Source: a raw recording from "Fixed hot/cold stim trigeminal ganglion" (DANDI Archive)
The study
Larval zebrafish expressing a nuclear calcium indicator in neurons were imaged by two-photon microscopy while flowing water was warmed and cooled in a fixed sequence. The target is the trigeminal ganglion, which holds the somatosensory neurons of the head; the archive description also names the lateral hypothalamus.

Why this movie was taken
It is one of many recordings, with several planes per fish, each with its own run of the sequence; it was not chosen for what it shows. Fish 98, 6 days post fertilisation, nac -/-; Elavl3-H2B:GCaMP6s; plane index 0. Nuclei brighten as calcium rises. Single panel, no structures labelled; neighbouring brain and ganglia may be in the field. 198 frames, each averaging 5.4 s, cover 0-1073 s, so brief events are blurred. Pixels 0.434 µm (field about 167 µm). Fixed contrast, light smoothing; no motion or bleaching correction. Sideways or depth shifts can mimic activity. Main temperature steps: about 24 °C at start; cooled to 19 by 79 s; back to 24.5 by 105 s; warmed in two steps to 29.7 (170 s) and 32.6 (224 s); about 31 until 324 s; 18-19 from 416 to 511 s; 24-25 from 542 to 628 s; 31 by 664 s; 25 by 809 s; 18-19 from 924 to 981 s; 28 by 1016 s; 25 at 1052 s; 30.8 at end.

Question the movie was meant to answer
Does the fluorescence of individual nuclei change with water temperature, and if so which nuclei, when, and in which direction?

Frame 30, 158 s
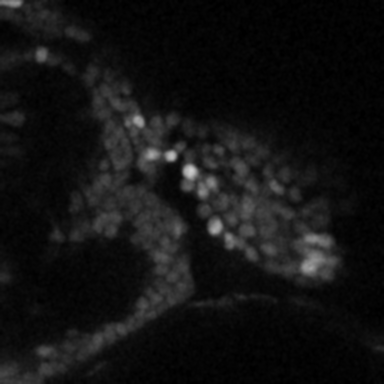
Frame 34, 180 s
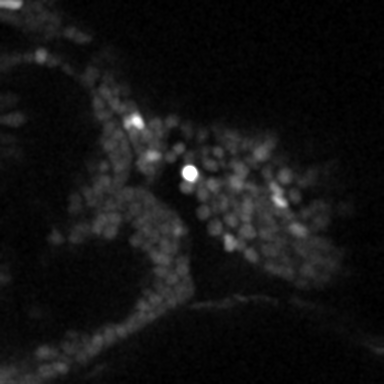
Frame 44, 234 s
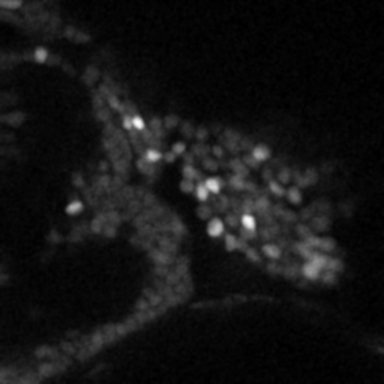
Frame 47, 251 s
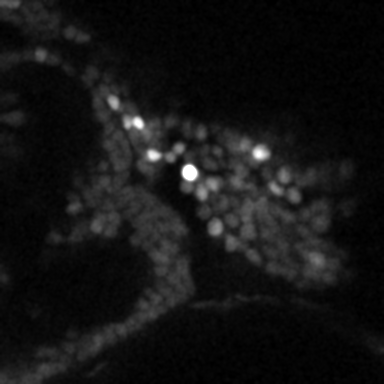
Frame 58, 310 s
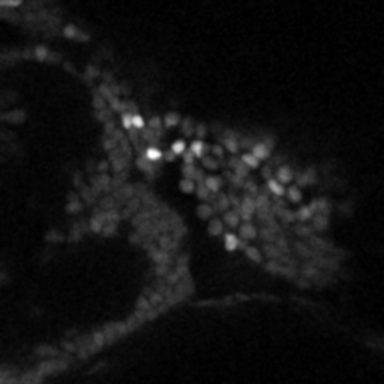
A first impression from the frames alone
The warming ensemble grows across three joint bursts, then fails in two faster warmings. The frames show the same tip/edge/interior set brightening together at 153-158 s, at 234 s, and most strongly at 648-654 s, when the tip saturates. Each collapse takes only one to a few frames. The group shows no comparable burst while water goes from 18-19 to 28 °C by 1016 s, or from 25 to 30.8 °C at the end. From the listed temperatures, both late ramps are steeper than the one near 648 s, and the last passes the roughly 29 °C at which that burst appeared. Neither a fixed threshold nor warming rate alone fits. Inference: the response depends on thermal history. About 90 s at 24-25 °C may have primed the group, while the recent 28 °C step or cold may have desensitised it. Movement-driven touch is the main rival, because the 648 s frame is blurred.

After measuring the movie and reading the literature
Face-sensing neuron cluster bursts sporadically, mostly when warm
A cluster of sensory neurons at one end of a young zebrafish's face-sensing ganglion fires together in rare brief bursts, mostly in warm water, but the proposed pattern of growing and then failing with earlier temperature did not repeat in any of five other recordings.

The trigeminal ganglion carries touch, temperature and pain from the head. At its outer tip in this fish lies a compact group of neurons, usually dim, that occasionally lights together. That part of the first reading is right, in 3 of 3 named bursts. Tip fluorescence rises about 1.5-fold over baseline at 158 and 234 s and at least 5.5-fold at 654 s, where it clips. Of seven nuclei measured, five, six and seven take part. Late in the movie the group stays near baseline (+0.24 and +0.17) with its cells still in view.

The story built on this is weaker. The first two bursts are equal, so nothing grows steadily. The second comes ten seconds after the water peaked, while it cools. The first late step stops at 28.1 °C, and the final ramp leaves two frames above 28.5 °C. A noisy threshold is not excluded.

The proposed sequence repeats in 0 of 5 other movies. In plane 2 of the same fish the first step evoked nothing and the next two did; in plane 3 only the second evoked a clear burst. Fish 48 burst in the kind of late step said to fail (1007 s, 27.7 °C). The test that would settle history, identical ramps after different holds in the same cells, cannot be run here. Tips of planes 2 and 3 resemble plane 0 (r about 0.75), plane 4 less so (0.55), and cells were not matched.

A warm bias is seen but not uniform. Of 26 sizeable joint events, 22 began at 27 °C or above: 18 of 18 in fish 98 and 48, but only 4 of 8 in fish 47, whose four largest began cooler. Three bursts in the main movie cannot establish it alone (p=0.111), and no single movie passes correction for six tests.

Movement was our stronger suspicion at first and lost ground. Frame 120 is truly blurred outside the ganglion, but only one of three bursts starts in such a frame. Image shifts measured outside the ganglion exceed chance in 2 of 6 movies, uncorrected, and in none after correction. Direct heat sensing, heat-evoked struggling and touch remain untested causes; no tail recording exists.

Averaging over 5.4 s could not make these bursts, but it hides the order of firing, and out-of-focus light may inflate the number of joint nuclei. No source paper was supplied or found (ten searches). The nearest work opened, PMC12633415, shows trigeminal responses to noxious heat above 37 °C. What remains is a clustered, brief, mostly warm joint burst in three fish; the thermal-history claim is unsupported.

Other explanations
1. Heat-evoked with a noisy threshold near 28-29 °C (about 45% as a contributor). For: 18 of 18 sizeable events warm in fish 98 and 48; the late step peaked at 28.1 °C and the end ramp had two frames above 28.5 °C; plane 2 rises in its last frame. Against: little response to the 195-224 s ramp; burst at 234 s while cooling; fish 47; fish 48 at 1007 s, 27.7 °C.
2. Movement or touch (about 30% as a contributor). For: frame 120 is among the 3 most blurred of 198 (z -6.6), in tissue outside the ganglion; fish 47's 599 s burst frame has a 2.0 px whole-image jump. Against: only 1 of 3 main bursts starts in a blurred frame; none at 234 s or in plane 2's 664 s burst; the 190 s blur brings little response. The first shift test, which included the ganglion, gave p=0.037, 0.080, 0.080, 0.399, 0.005, 0.011. Repeated on tissue outside the ganglion with joint onsets, p=0.136, 0.333, 0.384, 0.015, 0.500, 0.010: 2 of 6 uncorrected, 0 of 6 corrected. The movement link is thus weak. Blur is no proof of movement by the fish.
3. Thermal-history priming then desensitisation (about 10%). For: the step after the hold is largest in plane 0, plane 2 and fish 48. Against: not in planes 3 and 4; fish 48 nearly as large in the late step (1.11 against 1.38); fish 47 largest elsewhere. Not excluded, because cells were not matched and late steps were cooler.
4. Shift in position or depth (under 3%). Against: up to 13-fold rises, decay over two to three frames, stable baselines; the late depth index is moderately shifted but like that of burst frames 121-122.
5. Tip lost from the plane late (under 5%): baselines retained.

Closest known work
Nearest opened: PMC12633415 (search passages). Larval zebrafish trigeminal neurons expressing trpa1b:GCaMP6s respond to mustard oil; responses to noxious heat above 37 °C persist without Trpa1b; mustard oil sensitises aversion to 31.5 °C. Same: heat-responsive trigeminal neurons. Differs: noxious heat, no ramps, no joint tip bursts, no history test. Left as new: only the brief, spatially clustered joint bursts at non-noxious temperatures, cause unknown. PMC5499942 (opened): mechanosensory feedback during larval locomotion, with trigeminal neurons named as possible contributors; spinal, no temperature. PMC4179717 (opened): touch-pathway gating during embryonic movement; interneurons. PMC10624821 (abstract only): fly thermosensory ON responses independent of absolute temperature. None reports this pattern.

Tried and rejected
History dependence by matched windows in six movies: no repeat of the sequence. Movement by whole-image shift, then by tissue outside the ganglion: the association weakened and fish 48's vanished (0.005 to 0.500), though the event definition also changed. Depth index from plane 2. Blur index detects visibly blurred frame 120; in planes 3 and 4 it has many non-burst outliers. Stripe index failed to flag faint stripes visible in fish 48 near 648 s, so it is uninformative about an instrument event. Processing: averaging 13 raw frames (5.4 s) cannot create bursts in separate nuclei, but can merge firing up to 5 s apart, so 'joint' means within a frame and order is unknown. Clipping and gamma only compress the peak. One plane cannot exclude out-of-focus light between neighbouring nuclei, which would inflate counts of joint nuclei. Observed frames are the whole recording, not an excerpt, but it ends about 10 s after the last ramp passes 29 °C.

